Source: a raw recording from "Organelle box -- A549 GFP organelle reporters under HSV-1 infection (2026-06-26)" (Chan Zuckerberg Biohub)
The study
Live A549 human lung adenocarcinoma cells, each well carrying one GFP-tagged organelle marker, are left uninfected or infected with mCherry-tagged herpes simplex virus 1 (HSV-1) at MOI 3 and filmed on a spinning-disk confocal.

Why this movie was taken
It is one of 9 uninfected control fields (well A4) for the ACTB marker, for comparison with 32 infected fields (wells B4, C4). It was not chosen for what it shows. Four panels show one field: top left, GFP-tagged ACTB (actin cytoskeleton), a maximum projection that may not span the cells' whole depth; top right, label-free phase; bottom left, the virus's mCherry channel; bottom right, Hoechst (DNA). The last three are single planes. There are 7 frames, at 0, 3, 6, 9, 12, 15 and 18 h after virus was added to the infected wells; no virus was added here. Scale 0.352 µm per pixel. Cells can move, divide or detach unseen between frames. Fluorescence is shown with gamma 0.7 and fixed contrast, so the brightest parts can saturate; bleaching, drift and focus are not corrected. Fields of one well may overlap and are not independent replicates.

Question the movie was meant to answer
How do the GFP-ACTB signal, cell shape, cell number and nuclei look over 18 h without infection, as a baseline for the infected wells?

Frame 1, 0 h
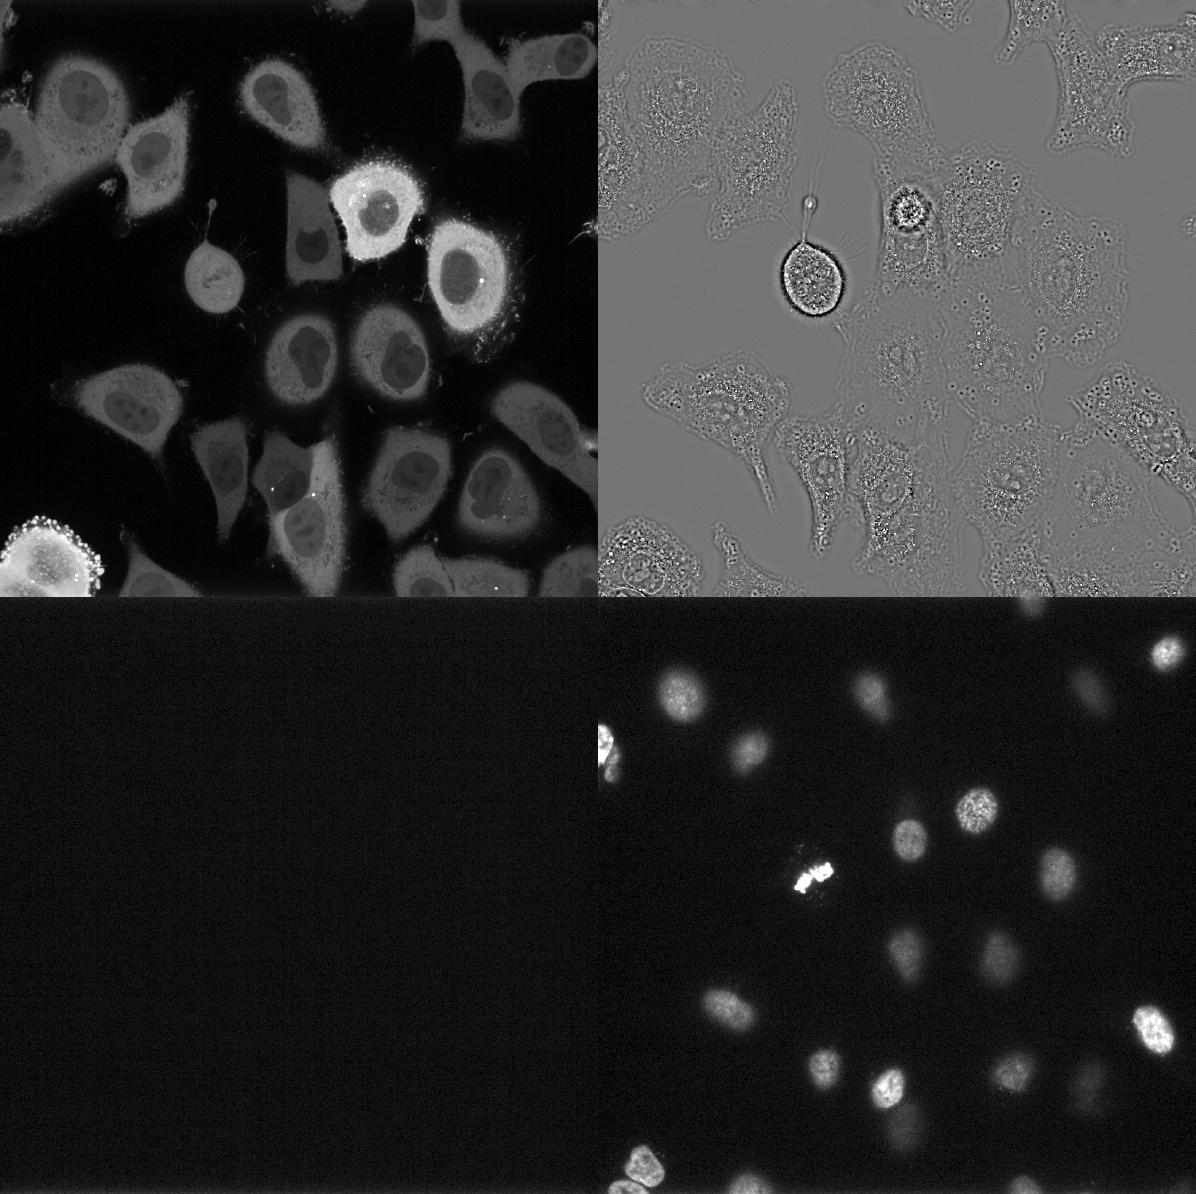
These are A549 lung epithelial cells, spread at moderate density with gaps between small groups. Actin normally cycles between soluble monomers and filaments that build the cortex, protrusions, adhesions and, in division, the contractile ring. GFP-ACTB enters both pools, so its intensity reports tagged actin abundance as well as assembly. In the infected wells, HSV-1 may alter cell shape, adhesion and nuclei; this virus-free field shows how much of that happens without it, and its mCherry channel is empty as expected.

The cells are mostly in interphase and well attached, with broad thin margins in phase. Most nuclei are oval, but the two medium-bright cells below the centre have notched nuclei and a cell at lower right has a kidney-shaped one, so irregular nuclei are present from the start. GFP-ACTB is mainly diffuse in the cytoplasm and dimmer in the nucleus, with few obvious stress fibres, so a large share is probably soluble, although thin filaments could be lost beneath that haze. A few cells are about three times brighter, probably from uneven expression of the tag. Their edges carry fine protrusions, and one very bright cell is ringed by rounded, bleb-like knobs.

One cell is in mitosis: it has rounded up, its chromosomes are condensed into an irregular plate that excludes GFP-ACTB, and thin fibres, probably retraction fibres, radiate from it. Its plate is bent and small DNA specks lie off it, so it may still be aligning chromosomes; whether it divides is open. A bright, still-spread neighbour has coarse, granular chromatin, possibly early prophase. A smaller rounded cell lies over one end of the dim cell above the centre; it shows no condensed chromosomes in this plane, so it is more likely loosely attached than mitotic.

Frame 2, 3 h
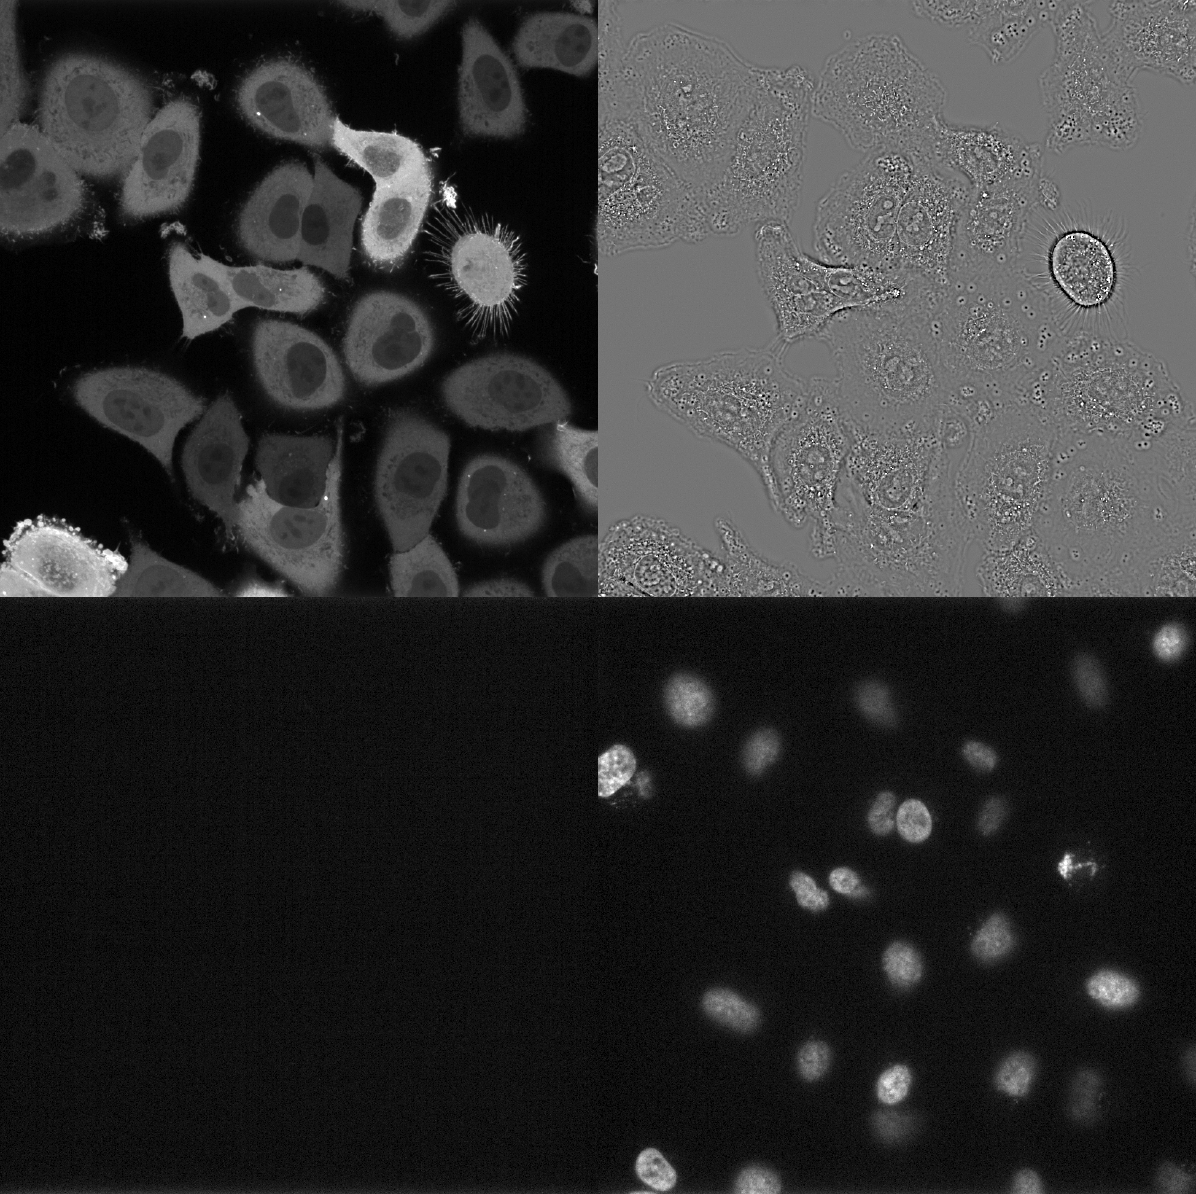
The uninfected cells are cycling. The cell that was in mitosis has probably divided: where it stood, two joined, re-spreading cells of matching GFP-ACTB level now each hold a decondensed nucleus, which suggests its uneven plate did resolve. One of the bright interphase cells, the one with granular chromatin at 0 h, has probably divided too, since an equally bright pair with two smaller nuclei occupies its place. Both cytokineses fell between frames.

The neighbouring bright cell has entered mitosis. It has rounded up, its chromatin is condensed and irregular, probably prometaphase, and a halo of GFP-ACTB-rich retraction fibres marks its former footprint. In other cells, such fibres help position the spindle and keep a memory of the interphase shape for re-spreading (PMC7614879), although spindles can also orient without them (PMC7521479).

A second dim cell now lies beside the dim one above the centre. It is most likely the rounded cell seen there in phase at 0 h, now spread: the resident cell's nucleus has not shrunk (about 175 µm² at 0 h and 185 µm² now) and the newcomer's GFP-ACTB is about a fifth brighter, which fits settling better than division. Most other cells remain spread, so rounding here includes normal mitotic change, which infected wells must be judged against.

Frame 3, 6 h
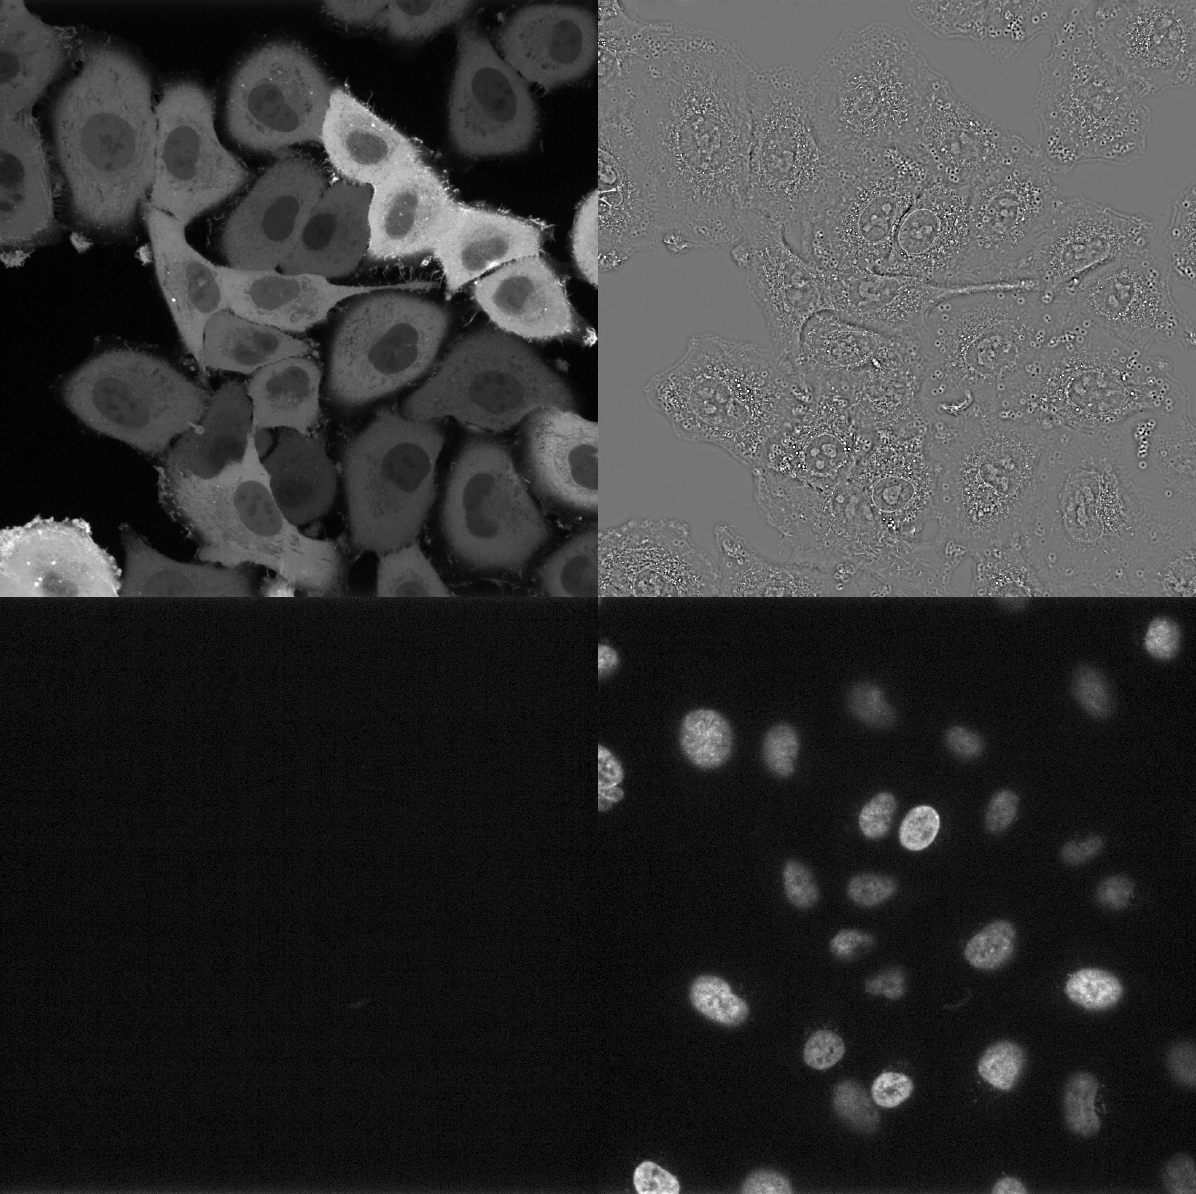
The uninfected cells keep dividing and re-spreading. The bright mitotic cell has completed division: two equally bright daughters lie side by side with decondensed nuclei, and its retraction-fibre halo is gone, as expected once daughters re-spread over the old footprint. The medium-bright cell below the first daughter pair has probably divided too, since two smaller cells with small, irregular nuclei and matching GFP-ACTB now occupy its place. Its rounding and cytokinesis fell between frames.

The earlier daughters have spread further. One sends a long, thin process toward the bright cells, reaching well past its 3 h edge, so it is probably a new protrusion, although a tail left by an unseen excursion is possible. Neighbours also shift and broaden, closing gaps.

GFP-ACTB remains mostly diffuse, with fine edge protrusions, and interphase nuclei look intact. The faint mCherry streak matches debris in phase and Hoechst, so it is not evidence of virus.

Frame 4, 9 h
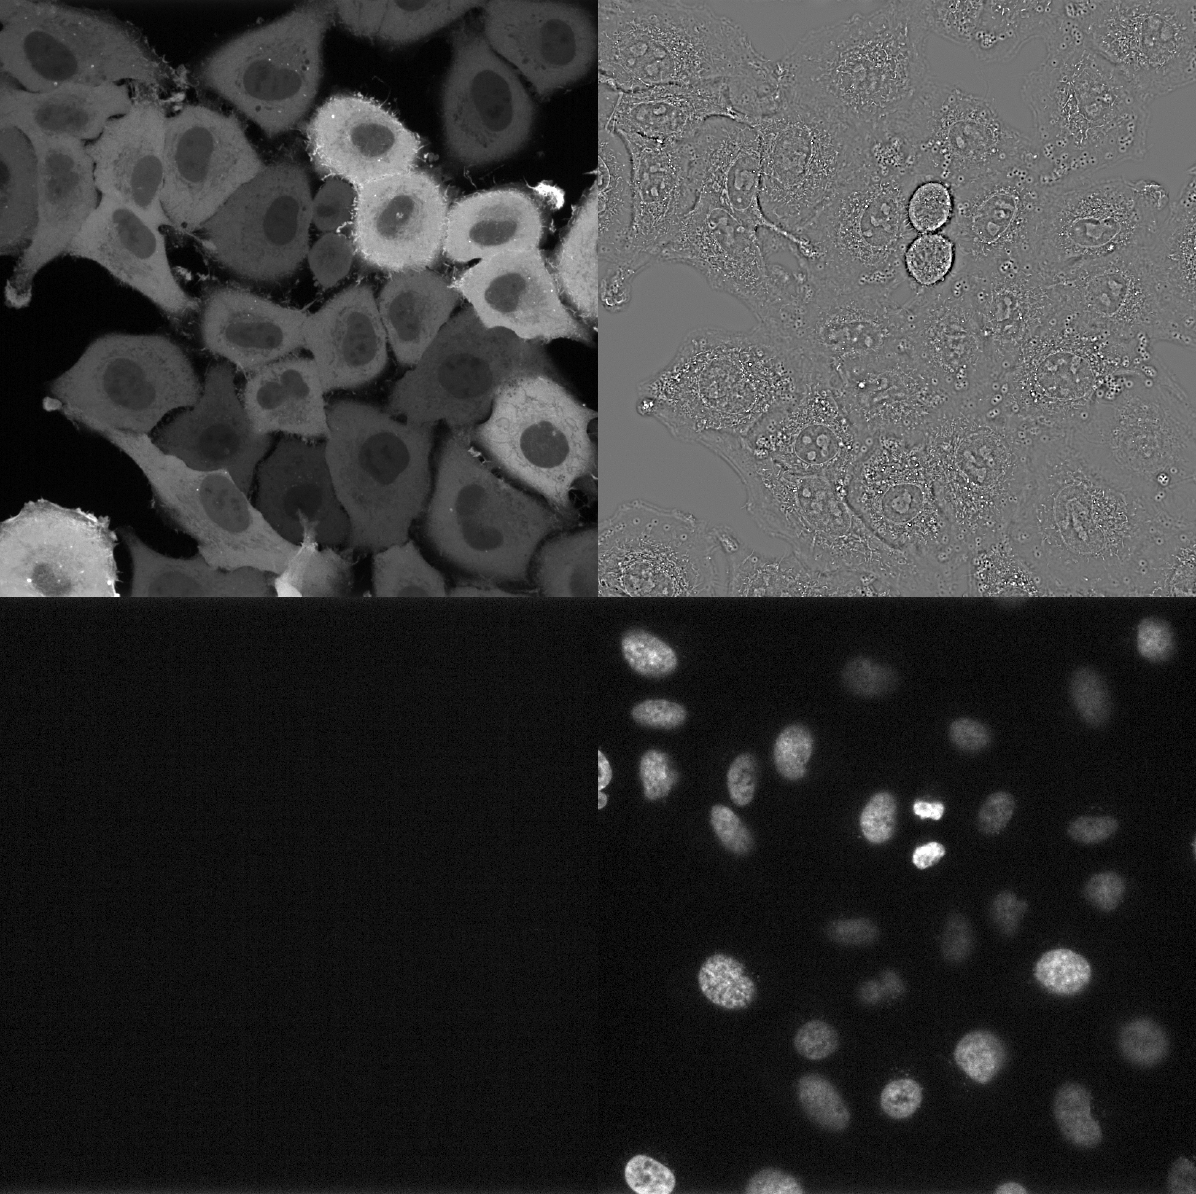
The uninfected cells are still dividing and are now migrating noticeably. The right-hand dim cell above the centre is in late mitosis: two rounded, matching-dim daughters touch end to end, each with a compact, bright chromatin mass. At 6 h its nucleus was already unusually bright, so it was probably in G2 or early prophase. Neither daughter has re-spread. Their GFP-ACTB is not obviously concentrated at the junction, though a thin ring could be hidden or already disassembled.

Two more divisions probably fell between frames. The larger cell below them is replaced by two smaller cells with dimmer nuclei. The large upper-left cell, whose nucleus was about 320 µm² and bright at 6 h, is replaced by two cells of equal GFP-ACTB with nuclei of about 185 and 165 µm², whose combined Hoechst signal nearly equals the mother's.

The earlier daughter pair has apparently moved up and left by several tens of micrometres, and its long process toward the bright cells is gone. In phase a shorter process still reaches from the pair back toward where it stood, which fits a trailing tail that is being withdrawn. Together with a cell that has moved in from the upper-left edge, these cells now crowd the former upper-left gap. The bright cells have become more compact, with dense fine edge projections. One daughter below centre has a clearly two-lobed nucleus, so irregular nuclei also occur without virus.

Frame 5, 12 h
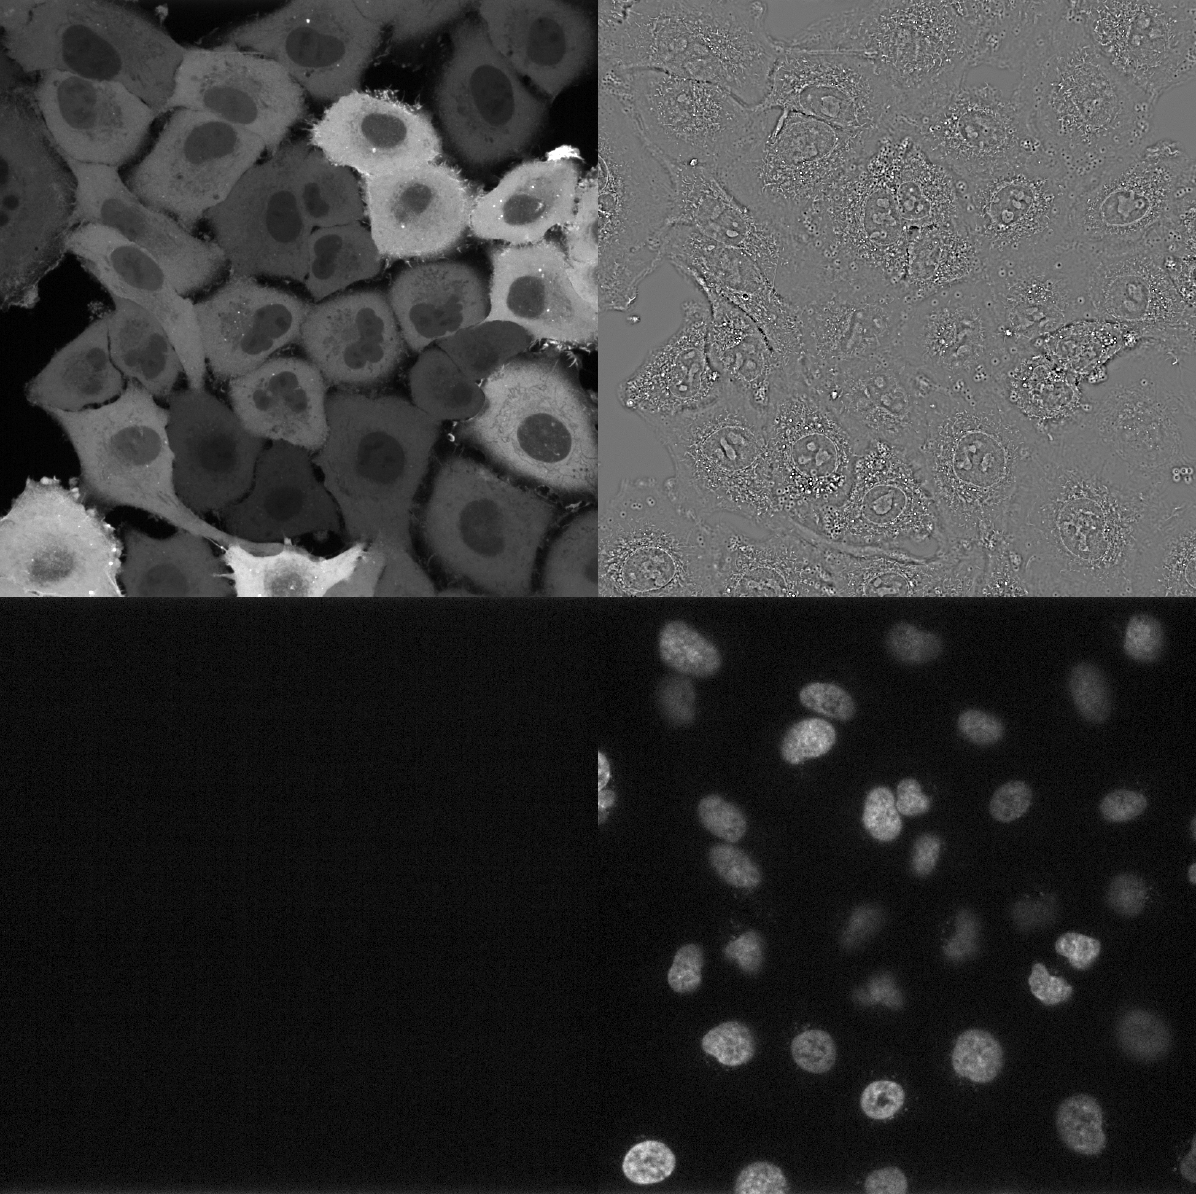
The uninfected cells have passed another round of divisions, and none is visibly in mitosis now. The two rounded dim daughters have re-spread, their chromatin decondensed into small, indented nuclei. Two more divisions probably fell between frames: the dim cell beside the bright group and the large cell at the left gap each had a bright nucleus at 9 h, suggesting late cell cycle, and each is now replaced by two smaller cells with matching GFP-ACTB and small, irregular nuclei.

The elongated cell at lower left has moved its body and nucleus up and left while a long, thin tail reaches back toward the bright cell at the lower edge, which fits migration with slow rear detachment.

Four medium-bright central cells, several probably recent daughters, now have strongly lobed nuclei beside a region of small GFP-ACTB-poor spots, possibly organelles pressing on the nucleus. A kidney-shaped nucleus at lower right has become rounder. Nuclear shape thus changes considerably without virus.

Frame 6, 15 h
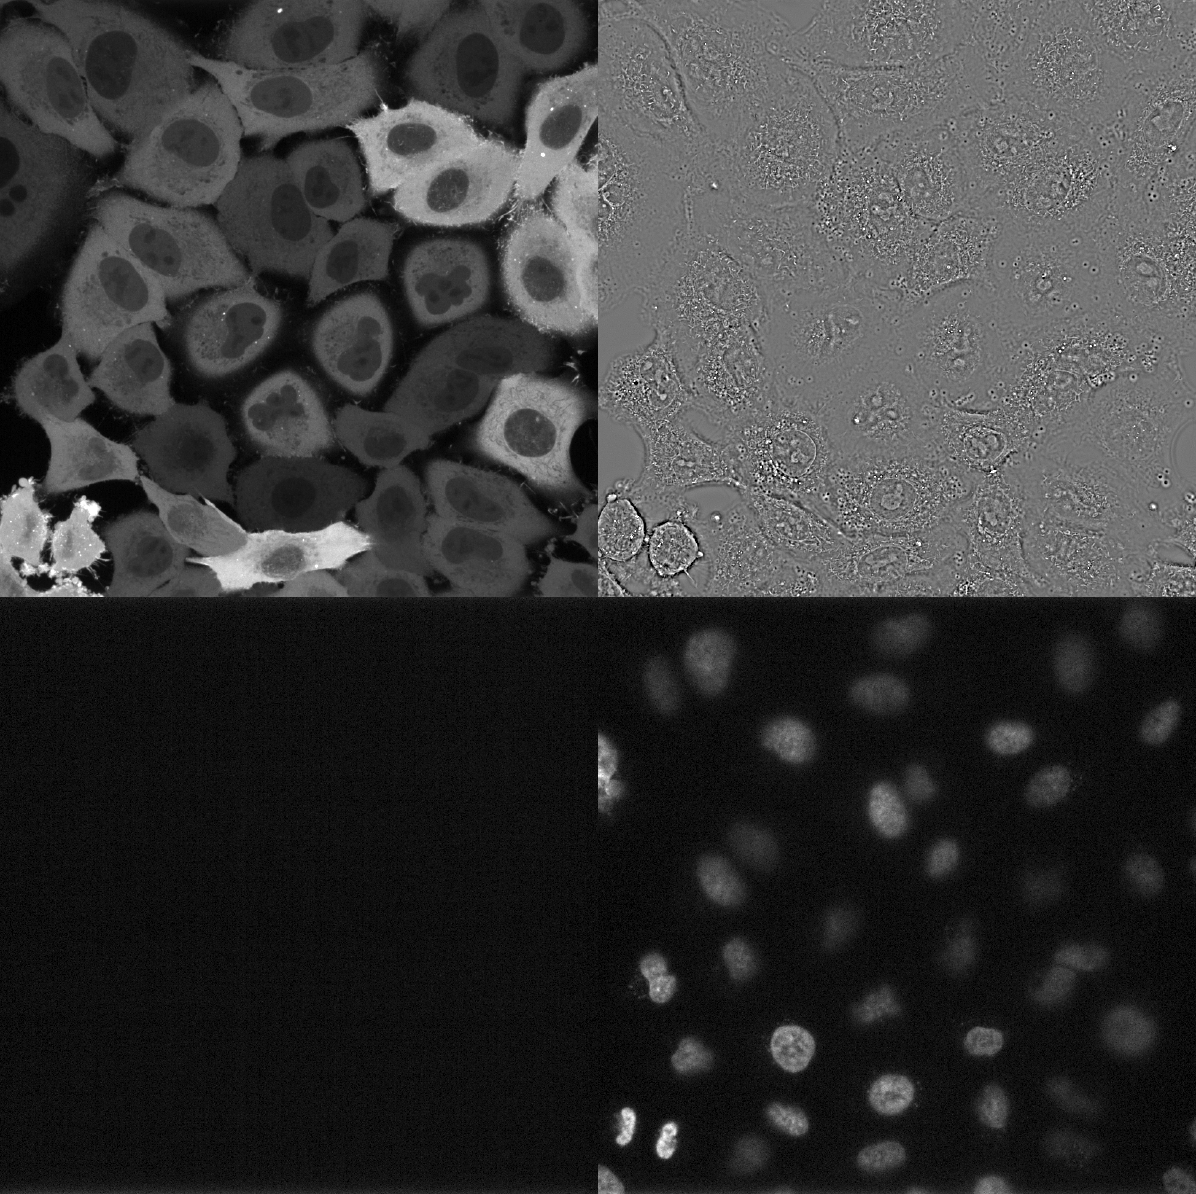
The uninfected cells are still dividing. The very bright cell at lower left is now two rounded cells lying side by side, phase-dark-rimmed, each with a compact, bright chromatin bar. The matched pair fits late mitosis better than apoptosis. GFP-ACTB-rich fibres and knobs surround them, probably retraction fibres and cortical blebs.

Three more divisions probably fell between frames. The tailed cell, the dim cell right of the lower centre and the large cell at lower right are each replaced by two smaller cells of matching GFP-ACTB. One presumed daughter of the tailed cell lies along the former tail's path, so whether the tail detached as part of migration cannot be judged.

The dim daughters from 9 h have spread further, and some indented nuclei nearby have smoothed. The four central cells keep their lobed nuclei but are more compact and pulled apart, without condensed chromosomes. Marked lobing can thus persist for at least 3 h without virus.

